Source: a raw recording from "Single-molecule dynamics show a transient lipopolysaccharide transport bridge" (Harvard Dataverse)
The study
The authors film single dye-labelled subunits of the LPS transport machine (LptA, B, C, D or E) in bacteria, inferred to be live Escherichia coli. By general knowledge, these proteins carry LPS from the inner to the outer membrane. The collection compares subunits and conditions: induction of LptC variants or an LptC-LptA fusion, LpxC inhibition, and controls.

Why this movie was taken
One of several recordings of labelled LptB (subunit inferred from strain number; dye unknown), the cytoplasmic ATPase of the inner-membrane complex, in cells induced with arabinose to make an LptC-LptA fusion; uninduced controls exist. Yellow to white: LptB by TIRF, which lights only the side of each cell next to the coverslip. Blue: cell bodies from one inverted phase-contrast still taken about 13 s earlier and repeated in every frame, so it cannot show change and may be offset. 150 frames, 0.10 s apart, 0 to 15.2 s of a 41 s recording; no stimulus during it. Crop 30.7 µm wide, 0.080 µm per pixel, smoothed, background subtracted, fixed contrast, no drift or bleach correction. Spots can vanish by bleaching, blinking or leaving the lit zone; some may be dye on the glass. Brightness and spot counts are not comparable between movies.

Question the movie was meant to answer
How do single LptB molecules move when the LptC-LptA fusion is made?

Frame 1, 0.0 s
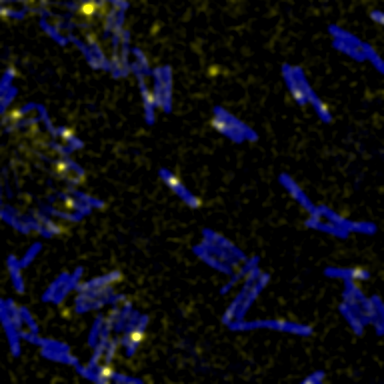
LptB is the ATPase that powers LPS export. In work on E. coli, an LptB pair binds beneath LptF and LptG in the inner membrane, and its ATP cycles push LPS through LptC onto a periplasmic bridge of LptA, which ends at LptD-LptE in the outer membrane. LptB never leaves the cytoplasmic face, so its motion reports on the machine above it. Complexes without a bridge should drift in the fluid inner membrane, whereas those bridged to the poorly mobile outer membrane should be held nearly still. The arabinose-induced LptC-LptA fusion changes the joint where the bridge begins, and the movie asks how LptB then moves.

At the start, detectable LptB is sparse. Many rods show no distinct spot, while others carry one or two compact ones, such as the isolated cell with one LptB spot along its body and a weaker one at its pole. Such compact spots suit slow or anchored LptB, since free cytoplasmic protein would probably smear within an exposure. The fainter haze over some clustered cells could be faster or out-of-focus LptB, or autofluorescence. A spot on bare glass between cells is probably stray dye. One frame cannot separate bridged from drifting molecules; persistence in place will be the test.

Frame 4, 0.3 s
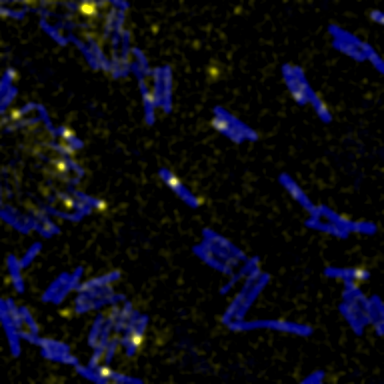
Many LptB molecules barely move over this interval, as expected if the complexes above them are held in place. The spot in the body of the isolated cell and several in the large cluster stay put within roughly a tenth of a micrometre, whereas a complex drifting freely in the inner membrane would probably wander a few tenths in 0.3 s. The interval is still short, and the probable stray dye on bare glass is just as still, so immobility alone does not prove a bridge.

Not all LptB is equally fixed. One bright spot in the lower cluster creeps about 0.3 µm, perhaps as a slowly diffusing or loosely tethered complex. By 0.2 s LptB also appears at the pole of a cell at the edge of the large cluster and stays there at 0.3 s. It may have diffused into the lit zone and been caught, or its dye may have left a dark state; no track leads to it. The weaker spots in the paired rods fade, which could be mobility, blinking or bleaching.

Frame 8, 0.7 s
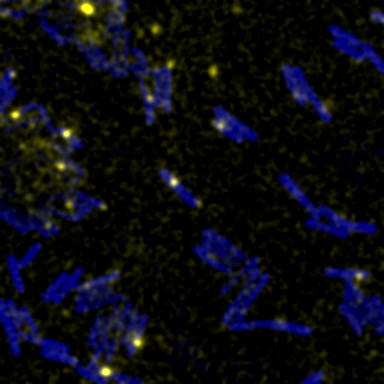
Most bright LptB molecules stay where they were, and after 0.7 s that points more firmly to slow or anchored complexes. LptB in the body of the isolated cell and four spots in the large cluster remain within about 0.1 µm, whereas an unbridged complex might by now have wandered about half a micrometre. This fits LPS machines held through the periplasm to the outer membrane, although LptB stuck in an aggregate would look the same.

The LptB that crept earlier in the lower cluster holds its position until 0.6 s, then shifts by at most 0.2 µm, so it looks slow or confined rather than freely diffusing.

LptB at the pole of the cell on the large cluster's edge dims without travelling, more like dye photophysics or a change in depth than escape along the membrane. The probable stray dye on bare glass also dims, by about a third at 0.4 s, and recovers in place, so fading alone does not show LptB leaving its complex.

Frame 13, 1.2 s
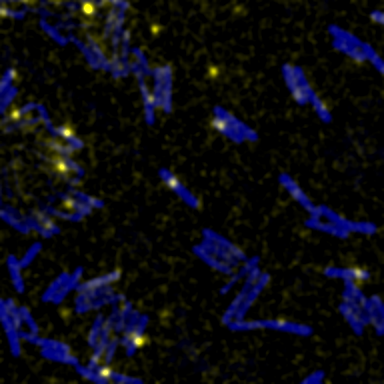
Most LptB stays with slow or anchored complexes past one second. LptB in the body of the isolated cell and the main spots along the large cluster's edge remain within about 0.1 µm, so each still seems tied to one patch of envelope. One of these cluster spots dims at 1.0 s and recovers at 1.1 s without moving, which suits dye flicker better than LptB unbinding and being replaced.

The LptB that crept in the lower cluster wobbles by no more than 0.2 µm, supporting a confined complex, perhaps on a flexible tether or in a small membrane area.

At the end of a short rod beside the upper cluster, LptB brightens at 0.8 s and is gone at 0.9 s, with no track leading away. Such abrupt loss suits bleaching or blinking of one or a few dyes, though fast escape that blurs out is possible. LptB at the pole of the cell on the large cluster's edge also disappears in place, so neither loss demonstrates release from a bridge.

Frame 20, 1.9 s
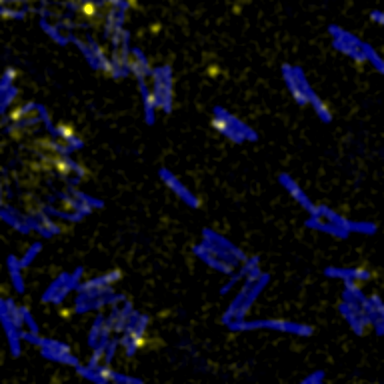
Individual LptB molecules go dark without first moving far, so these losses do not show complexes escaping their anchors. LptB in the body of the isolated cell stays within about 0.1 µm to 1.2 s, then dims from a point about 0.2 µm aside and is undetectable by 1.8 s. A complex coming loose could do this, but so could two neighbouring labelled sites, the brighter going dark first. At that spacing they would have to belong to different complexes, because the two LptB copies of one exporter sit together beneath LptF and LptG.

The bright LptB spot at the lower cluster's bottom edge drops abruptly at 1.6 s, yet a weaker signal stays in the same place. One of several dyes probably went dark while other labelled LptB remained held. LptB in the short rod above the right-hand cluster also fades without a track.

The surviving spots along the large cluster and in the paired rods barely move, extending slow or anchored behaviour to nearly 2 s. The LptB that crept earlier steps back about 0.25 µm by 1.5 s and out again by 1.9 s, so it still roams a small patch.

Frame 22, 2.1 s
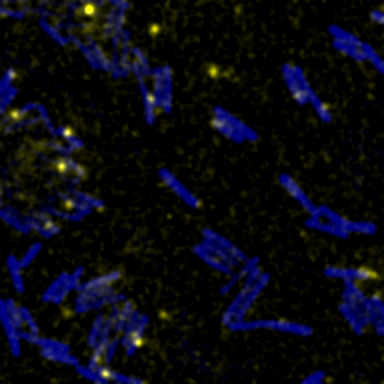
Held LptB and more mobile LptB now seem to coexist. The main molecules along the large cluster's edge stay within about 0.1 µm, as expected if their complexes are tied through the periplasm. At the end of the short rod above the right-hand cluster, LptB instead goes from two weak spots to a streak about 1 µm long by 2.1 s. A complex sliding in the inner membrane could produce this, but so could two neighbouring molecules brightening together. Either way, this rod's earlier fade was not final loss of all its LptB.

In the lower part of the large cluster, LptB appears by 2.0 s and remains in place at 2.1 s. With no approach track, dye recovery and capture of a fast molecule both remain possible. LptB in the wide, side-by-side cells dims sharply without travelling, again suiting photophysics. The weakened spot at the lower cluster's bottom edge brightens in place, so its earlier drop may have been partly blinking.

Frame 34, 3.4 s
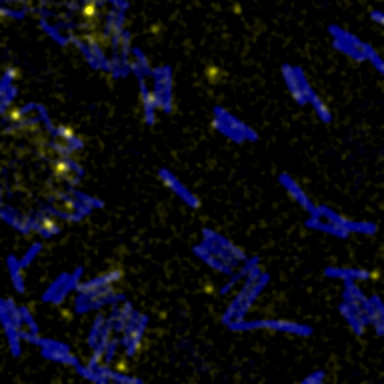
One LptB now travels farther than its neighbours: in the lower cluster, the spot that had been creeping slides another 0.4 to 0.5 µm along its rod between 2.1 and 2.5 s, staying compact as it dims. It ends about 0.8 µm from where it began at 0 s and then rests as a weak spot. Slow diffusion or a loose tether fits, though a second, weaker spot nearer the start means several molecules are present and could exchange brightness. Most LptB on the large cluster remains held, four spots staying within about 0.1 µm past 3 s.

At the lower cluster's bottom edge, the bright LptB spot largely disappears between 2.3 and 2.6 s, as another appears about 1.5 µm away. A faint signal stays at the old site and the new spot lies about 0.6 µm outside the cell outline, so stray dye or a separate molecule is likelier than a hop.

At the end of the short rod, the streak resolves into a stationary outer spot and a weaker inner one, about 1.1 µm apart, which favours two sources over a sliding complex. The outer one sits about 0.4 µm beyond the outline, so it may be stray dye. Weak LptB also returns in the isolated cell's body by 3.2 s, roughly 0.4 µm from the site bright at the start.

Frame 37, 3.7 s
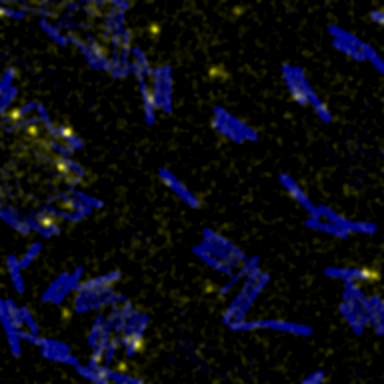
Held LptB keeps its place while other signals switch on and off around it, which again favours anchoring plus dye flicker over complexes travelling. Three spots on the large cluster stay within about 0.1 µm; LptB at its lower edge shifts by about 0.2 µm, within the wobble expected of a flexible tether.

In the upper cluster, the brightest LptB spot persists to 3.6 s and is gone by 3.7 s with no track. This one-step loss fits a dye going dark, though fast escape cannot be excluded. Inside the large cluster, LptB appears at 3.6 s and remains there at 3.7 s, either capture of a fast molecule or dye recovery. LptB at the lower cluster's right side brightens by 3.5 s at the place where the creeping molecule came to rest and a weak signal had stayed, so recovery of a held dye explains it without a jump.

At the end of the short rod, inner LptB reappears by 3.7 s while the outer spot remains, but about 0.4 µm farther toward the pole than the earlier inner signal. It could be that complex after a slow move, or a different molecule.

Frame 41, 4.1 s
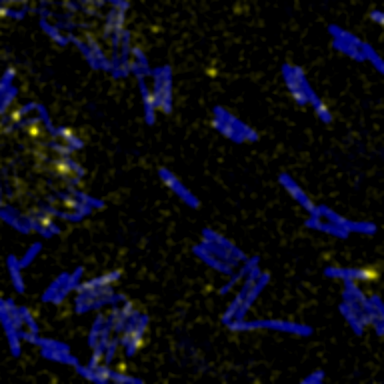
LptB on the large cluster remains held while its dyes flicker: the established spots stay within about 0.1 µm to 4.1 s, as expected if their complexes are tied through the periplasm. LptB at this cluster's lower edge blurs and weakens at 3.8 s, then sharpens again in nearly the same place by 4.0 s. Brief loosening on a tether is possible, but partial blinking over background haze explains it as well.

The LptB that appeared inside the cluster at 3.6 s brightens and stays within about 0.2 µm for half a second, so this molecule is slow or anchored however it arrived. A probable dye spot on bare glass fades over the same interval, so dimming again cannot be read as release.

At the end of the short rod, two signals about 0.6 µm apart blend at 4.0 to 4.1 s because the inner LptB brightens sharply. The light still fits two sources about 0.5 µm apart, so unequal flicker explains most of the blending and any real approach is only about 0.1 µm.

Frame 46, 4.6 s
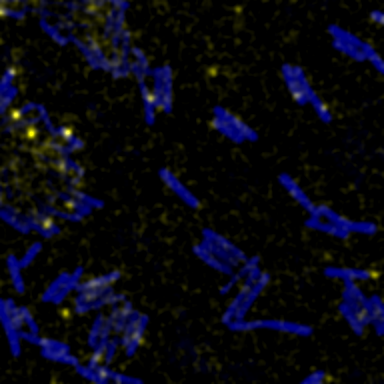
Held LptB is again lost by going dark rather than by visibly leaving. On the large cluster's outer side, one bright spot stays within about 0.1 µm until 4.5 s, then is almost gone at 4.6 s with no track. That one-step loss suits a single dye bleaching or blinking, though escape fast enough to blur out is possible.

Deeper in this cluster, the brightest LptB is still until 4.3 s, then shifts about 0.25 µm by 4.5 s and stops. A complex moving within a small membrane patch or on a flexible tether could do this, as could a switch in brightness between two unresolved molecules. Its bright neighbours barely move.

At the short rod's end, the merged spot loses its inner part by 4.2 s, leaving weak LptB at the outermost position until 4.6 s. This favours unequal flicker of two molecules over one complex moving to meet the other.

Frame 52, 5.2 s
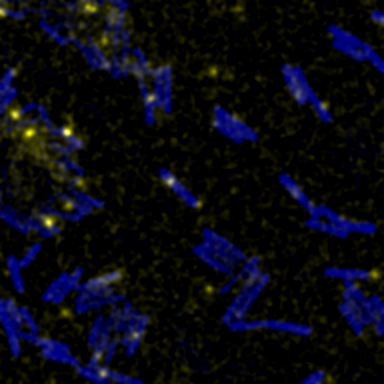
LptB in the isolated cell brightens at a new site and is held as soon as it is bright. The weak LptB in this cell's body is lost by 4.5 s; a signal about 0.3 µm away appears at 4.7 s, is bright by 4.8 s and stays within about 0.2 µm through 5.2 s. A diffusing complex could have been caught on a periplasmic bridge, but no approach track is visible and the cell already held labelled LptB, so recovery of another dye fits equally well. A spot on bare glass that had gone dark near 4.6 s is also back in place by 5.0 to 5.1 s, so appearing and then holding position is not proof of capture.

At the lower cluster's right side, LptB brightens from 4.7 to 4.9 s, then drops sharply without travelling, again suiting photophysics. Held LptB on the large cluster persists past 5 s. Its deeper bright molecule shifts only about 0.15 µm and blurs slightly, remaining confined after its earlier shift.

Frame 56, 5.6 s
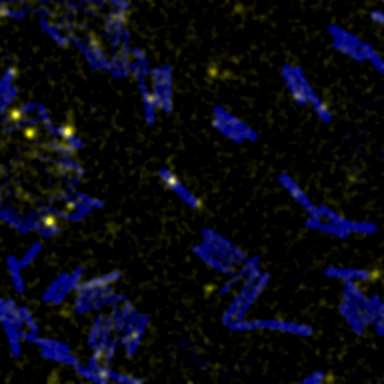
LptB in the isolated cell is still held: it recovers from its brief dimming and stays within about 0.2 µm through 5.6 s. A complex diffusing freely in the inner membrane would probably have moved farther in the 0.8 s since this molecule became bright, so slow or anchored LptB fits better, whether it was captured there or its dye simply recovered.

The four main LptB spots on the large cluster also keep their places. The deeper one sharpens again without travelling while the haze around it thins, so its earlier blur may have come partly from faster or out-of-focus LptB nearby rather than from loosening of its own complex. Weaker LptB at the cluster's lower right dims and returns within about 0.2 µm, suiting dye flicker.

In the upper cluster, two LptB spots disappear, one by 5.4 s and the other by 5.6 s. Neither leaves a clear track, so bleaching or blinking remains likelier than demonstrated release.

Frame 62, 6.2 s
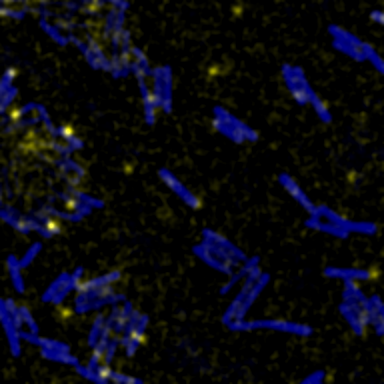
One LptB that had looked held now moves: at the large cluster's lower edge, the bright spot creeps about 0.4 µm toward the outside between 5.6 and 6.2 s, staying compact throughout. It goes in small steps rather than one jump, so the complex is probably diffusing slowly or shifting on a loose tether. Two unresolved molecules trading brightness could mimic this, since the spot dims at 5.7 to 5.8 s and then recovers. The cluster's two upper edge spots stay within about 0.1 µm, so this is not whole-field drift.

The deeper LptB in the cluster holds its place to 5.9 s, weakens at 6.0 s and is gone by 6.1 s. Haze beside it is stronger by 6.2 s, but it was also strong at 5.7 s while the molecule was bright, so it does not show release into a mobile pool. LptB in the isolated cell likewise fades in place at 6.2 s after about 1.3 s of holding, again suiting bleaching or blinking.

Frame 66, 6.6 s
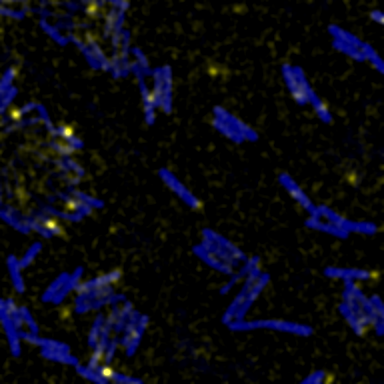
LptB that had crept along the large cluster's lower edge is held again: its spot stays within about 0.1 µm from 6.2 to 6.6 s, even as it dims from 6.3 s and then recovers. Creeping followed by a stop suits a complex confined to a small membrane patch or on a loose tether better than steady drift, although two unresolved molecules trading brightness remain possible. The cluster's other main edge spots also keep their places.

Deeper in this cluster, the haze thins while the edge spots persist. Faster or out-of-focus LptB leaving the lit zone could explain this, as could bleaching.

In the lower cluster, LptB on the right side weakens in place by 6.5 s and is nearly gone at 6.6 s, again suiting dye loss. LptB at the bottom edge instead brightens by 6.4 s and stays within about 0.2 µm, so labelled protein there is slow or anchored, with no track suggesting it came from the fading site.

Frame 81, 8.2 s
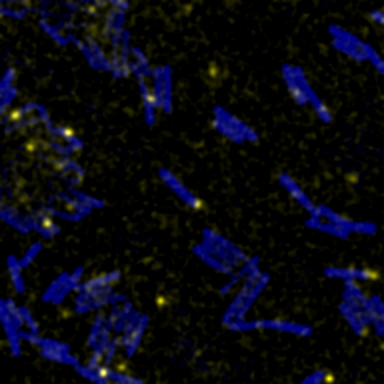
LptB at the large cluster's lower edge behaves like a complex held on a leash. Its spot goes back about 0.3 µm toward the cluster between 6.6 and 8.2 s, with a brief outward step near 7.3 s, undoing much of its earlier outward creep. That reversal fits a small membrane patch or flexible tether better than steady drift, though unresolved neighbours trading brightness remain possible. The cluster's two upper edge spots barely move. LptB at its lower right vanishes by 7.7 s and is back in place at 8.0 s, so that loss was blinking or a change in depth rather than bleaching.

Deeper in the cluster, LptB appears by 7.3 s and stays within about 0.2 µm, with no approach track to show capture. LptB at the isolated cell's pole brightens in place.

At the lower cluster's bottom edge, the main LptB shifts about 0.3 µm while a second spot glows about 1.5 µm away. If this is the site seen earlier, their coexistence favours two molecules over one that hopped.

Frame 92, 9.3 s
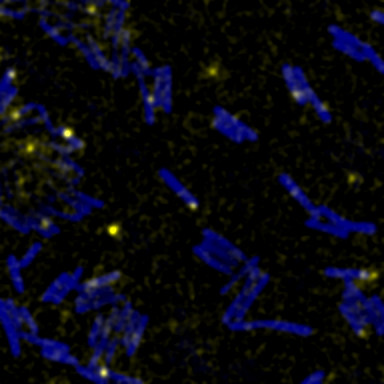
Held LptB keeps its place in the envelope while individual dyes flicker. Deep in the large cluster, the LptB that appeared by 7.3 s stays within about 0.1 µm through 9.3 s. Two seconds in place suits a complex tied through the periplasm, or an aggregate. The two upper edge spots also hold, one dimming to 8.6 s and then recovering in place.

The leashed LptB at the lower edge weakens from 8.6 s, returns at 8.9 s and is faint again at 9.3 s, all within about 0.2 µm, so dye flicker fits better than release. LptB at the isolated cell's pole shifts about 0.3 µm inward by 8.6 s as it dims, then stops: a short loose move, or a second molecule taking over.

At the lower cluster's bottom edge, the main LptB outlasts its companion, lost by 8.4 s, again favouring two molecules. A very bright spot appears on bare glass at 9.3 s, probably stray dye landing or switching on.

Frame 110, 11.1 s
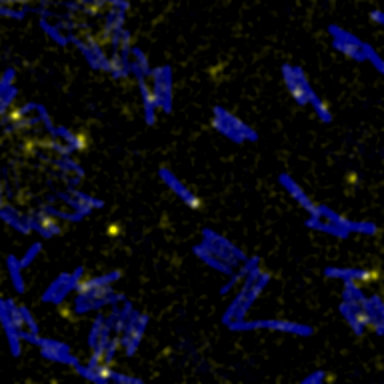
A long-held LptB site on the large cluster's upper outer edge goes dark within a single 0.1 s frame at 11.0 s, and in that same frame a dimmer signal appears about 1.2 µm away at the nearby cell end, broadening by 11.1 s. The coincidence makes this a better candidate for release than earlier losses: the signal had also edged about 0.15 µm in the second before. But 1.2 µm in 0.1 s is too fast for a large inner-membrane complex, so a hop would need LptB freed into the cytoplasm and held again at once. No track joins the sites, and faint signal already sat near part of the new glow, so one dye going dark as others brighten remains likely.

The cluster's other upper spot and its deeper LptB stay within about 0.15 µm, the latter now held for almost 4 s despite flicker. The leashed LptB at the lower edge fades and recovers in nearly the same place. At the isolated cell's pole, LptB brightens about 0.25 µm farther out at 9.9 s and is back by 10.4 s, a small excursion or a neighbour flickering. At the short rod's end, inner LptB is lost by 10.2 s and returns by 11.1 s while the outer spot persists, again favouring two sources.

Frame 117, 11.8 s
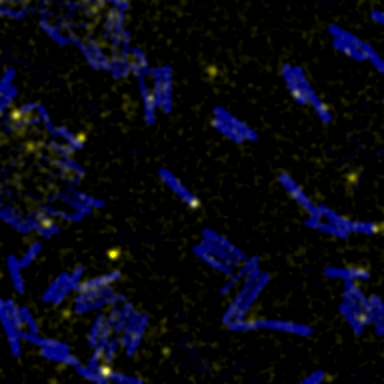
The LptB signal that appeared near the cell end on the large cluster's edge is held there: its broad, elongated glow narrows to one compact spot by 11.7 s and ends within about 0.3 µm of where it began. If this was a complex released from the lost site, it was caught again almost at once. Its early double shape fits two neighbouring molecules, one going dark, at least as well, so the case for release is not strengthened.

Deeper in the cluster, LptB blurs out by 11.6 to 11.7 s and is weakly back in place at 11.8 s, suiting flicker over background haze. The leashed LptB below it stays within about 0.2 µm.

At the short rod's end, outer LptB is lost by 11.2 s while inner signal persists. LptB also appears at a pole of the branched chain above it by 11.6 s and stays.

The bright spot on bare glass dims at 11.7 s and reappears about 2 µm away at 11.8 s, probably stray dye detaching and sticking again; a second particle is possible.

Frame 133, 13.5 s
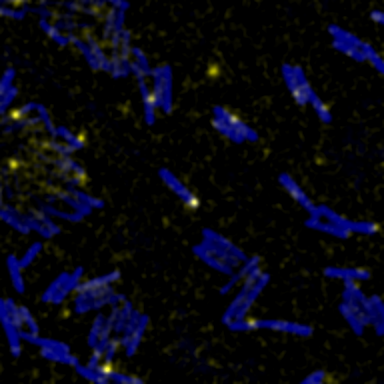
The leashed LptB at the large cluster's lower edge goes dark by 12.1 s and has not clearly returned by 13.5 s. That is longer than its earlier lapses, so bleaching or a long dark state is likely; no track shows release.

LptB near this cluster's cell end dims sharply at 12.6 s but recovers in place and stays within about 0.1 µm. Nearly 2 s of holding shows a slow or anchored complex there, however it arrived. The weakly recovered deeper LptB is lost into haze by 12.1 s. Another spot, roughly 2 µm away, is bright by 13.1 s and creeps about 0.25 µm by 13.5 s while staying compact, so this complex is slow or loosely tethered rather than fixed; capture or dye recovery could have brought it into view.

In the wide, side-by-side cells, LptB becomes clear at 12.6 s and stays within about 0.2 µm to 13.5 s. The isolated cell's polar LptB holds throughout. At the lower cluster's bottom edge, a companion glows beside the main LptB only around 12.3 s, so at least two molecules are present.

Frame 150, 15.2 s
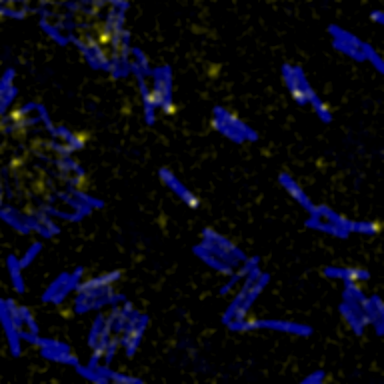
LptB stays predominantly held to the end. At the isolated cell's pole it stays within about 0.2 µm through 15.2 s, nearly 5 s since its last small excursion, as expected of a complex tied to the outer membrane; aggregation, or confinement at the pole, could also hold it.

Deep in the large cluster, the LptB that had begun to creep goes farther, reaching about 0.6 µm from its first position by 13.7 s, then returns nearly to it by 14.9 s. Out-and-back motion of a compact spot suits a leashed complex, though two unresolved molecules trading brightness could mimic it.

In the upper cluster, a very bright spot flashes at the edge for two frames near 13.8 s, just outside the outline and as bright as the stray particle seen on glass, so it is probably dye landing briefly. Another spot appears 3 to 4 µm away by 14.1 s, too far to be credibly the same complex. By 14.9 s two spots coexist there, about 1 µm apart, and one dominates at 15.2 s. In the rods below this cluster, LptB appears at one pole by 14.3 s and stays, through capture or dye recovery.

The lower cluster's main LptB is lost in place after 14.9 s, suiting dye loss. The leashed site shows no signal above the haze.

Mostly held LptB fits working bridges with the fusion, but only the uninduced control can show the fusion's contribution.

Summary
LptB is the cytoplasmic ATPase that drives LPS out of the inner membrane. In a working machine it sits below LptF and LptG, and through LptC and an LptA bridge it is linked to LptD-LptE in the outer membrane [PMC6744409], whose poor mobility should hold it still. From 0 to 15.2 s, most LptB bright enough to follow kept its place: half of the signals followed for 1.2 s or longer moved less than about 0.1 µm in 1 s. Sites at the large cluster's upper edge and in a rod beside the upper cluster are occupied in essentially every frame, with scatter of only 0.03 to 0.04 µm, but one dye spot on bare glass is just as still and long-lived. A few compact signals did move: one in the lower cluster ended about 0.8 µm along its rod (0 to 2.5 s), one at the large cluster's lower edge crept about 0.4 µm (5.6 to 6.2 s) and largely returned by 8.2 s, and one deep in that cluster went out about 0.6 µm and back (13.1 to 14.9 s). Most signals vanished in place, suiting bleaching or blinking. The best candidate for release, at 11.0 s, swapped sites within one 0.1 s frame, left no connecting track and could be two molecules.

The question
Partly. With the fusion induced, detectable LptB is mostly held, with small confined movements, and I saw no unambiguous long track of free diffusion. Followed the same way, the typical LptB was also nearly still in two uninduced recordings, so holding itself does not require the fusion. The difference was in the mobile tail: frame-to-frame moves above 0.2 µm made up about 1% here and 2 to 5% in three other induced recordings, against about 8% in both uninduced ones, where some LptB ran up and down its cell. That suggests fewer mobile complexes with the fusion, as expected if it helps keep bridges intact, but it rests on six short recordings, and differences in dye density or day could contribute. Aggregates or dye on the glass would also stay still. Fast LptB may blur into the haze within an exposure, so compact spots over-represent slow molecules and the true mobile fraction is unknown.

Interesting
First, some compact LptB moved out and back (5.6 to 8.2 s and 13.1 to 14.9 s). It may sit on a flexible tether or in a small membrane patch; moderately likely, since unresolved neighbours could mimic it. A bridge is not the only way to confine: in other work the inner-membrane protein TonB was confined to a region about 0.27 µm in radius [PMC5147803]. Confinement analysis of longer-lived dyes, with LptD tracked in a second channel, would test for shared motion.

Second, LptB in the isolated cell's body went dark near 1.8 s, was weakly present about 0.4 µm from the first site from 3.2 to 4.4 s, then bright from 4.8 s within about 0.2 µm of the first site. Several blinking dyes are likeliest; one complex moving between holding places, or refilling of a bridge site, is a guess. Blinking rates in fixed cells, and imaging after deliberate bleaching, would separate them.

Third, LptB was sometimes held at cell ends: the isolated cell's pole, a rod below the upper cluster from 14.3 s, and the branched chain's from 11.6 s. Poles might trap bridges or collect aggregates, but numbers are small, the outline may be offset, and one persistent spot at a rod's end lay about 0.4 µm beyond the outline and may be stray dye. Mapping many cells against total LptB and an aggregate marker would tell.

